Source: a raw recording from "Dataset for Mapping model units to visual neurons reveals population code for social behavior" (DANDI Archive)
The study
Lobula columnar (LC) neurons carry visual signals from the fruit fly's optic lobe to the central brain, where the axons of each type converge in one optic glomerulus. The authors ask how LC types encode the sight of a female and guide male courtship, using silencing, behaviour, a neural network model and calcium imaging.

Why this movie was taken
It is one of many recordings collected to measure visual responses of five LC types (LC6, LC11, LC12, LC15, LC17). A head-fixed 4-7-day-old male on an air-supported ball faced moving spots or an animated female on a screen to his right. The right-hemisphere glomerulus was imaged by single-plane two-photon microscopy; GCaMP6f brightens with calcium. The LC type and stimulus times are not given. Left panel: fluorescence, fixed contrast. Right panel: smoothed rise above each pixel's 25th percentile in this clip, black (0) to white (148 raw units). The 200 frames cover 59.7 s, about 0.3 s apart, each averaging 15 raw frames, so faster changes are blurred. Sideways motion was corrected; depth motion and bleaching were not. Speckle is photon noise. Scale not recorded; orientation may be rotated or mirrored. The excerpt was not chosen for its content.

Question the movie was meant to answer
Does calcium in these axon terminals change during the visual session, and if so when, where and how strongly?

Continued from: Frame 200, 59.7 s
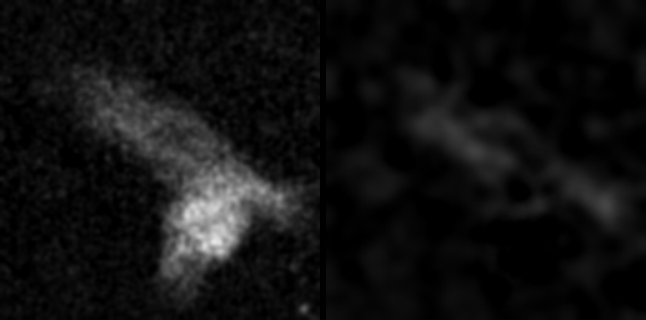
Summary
LC neurons collect visual signals in the lobula and send axons to one optic glomerulus. There, firing should open calcium channels in their terminals, trigger transmitter release and brighten GCaMP6f. Over this minute, much of the change was probably brain movement. Arm and prong brightened together as the tail and isolated spot dimmed, strongly at 1.8, 9.0 and 32.7 s and again near 6.0, 13.5, 18.6, 21.9, 27.6, 37.2 and 39.9 s. Calcium entry would not redraw the neuropil this way.

On top of these shifts, small groups of boutons brightened for about 0.3–1 s, at 9.3–9.6, 16.8, 23.1, 25.5, 29.7, 31.2, 34.5, 35.1 and 54.9 s. Other frames with a similar outline lack these points, so most are probably calcium. At 52.2 s a broader rise covered the lower core and tail, with a slight lift in the arm and prong, and faded over about a second. From 42.9 to about 57 s the tail stayed mildly elevated and the arm dim, probably a plane offset. Arm and prong were brightening weakly again by 59.7 s.

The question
Yes, probably, but briefly and mostly in small patches. The best case is the beaded flank: the same beads lit up at 31.2, 34.5, 35.1 and 54.9 s, at different depth offsets and not in the strong shifts between them. They topped the rise scale (148 raw units) at 34.5 and 35.1 s. The lower-edge points at 16.8 and 25.5 s also repeat each other. The upper core rose by about a quarter at 9.3 s. The most widespread candidate is 52.2 s, with a steady outline. Much of the larger arm signal is not calcium: at 27.6 s the arm and prong are bright while the tail is thinned and the core shows no rise. Without stimulus times or a depth reference, I cannot call any change visual with confidence.

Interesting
First, separate groups of boutons light up repeatedly, each as a unit. One or a few LC axons may signal within an otherwise quiet glomerulus; about 65 LC6 cells, for example, share theirs (PMC7744102). Confidence is moderate. Sparse labelling, fast volumetric imaging and a calcium-insensitive red marker would test this.

Second, the empty background darkens gradually and recovers abruptly twice, at about 8.4–9.9 and 51.6–53.4 s, and the core brightens during both. Similar dips occur in other recordings of this dataset, some but not all with a strong glomerular rise. They may be stray screen light lost as a dark object grew, making these the likeliest visual responses. Confidence is moderate to low; the stimulus log would settle it.

Third, depth shifts recur every few seconds until about 41 s, then are absent for roughly 17 s. The male may have switched from movement to rest. Walking weakens small-object responses in LC11, LC12 and LC15 glomeruli, but not detectably in LC6 or LC17 (PMC9651947), so state could matter here. I am fairly confident of the pattern but not its cause; ball tracking and video of the proboscis and abdomen could identify it.

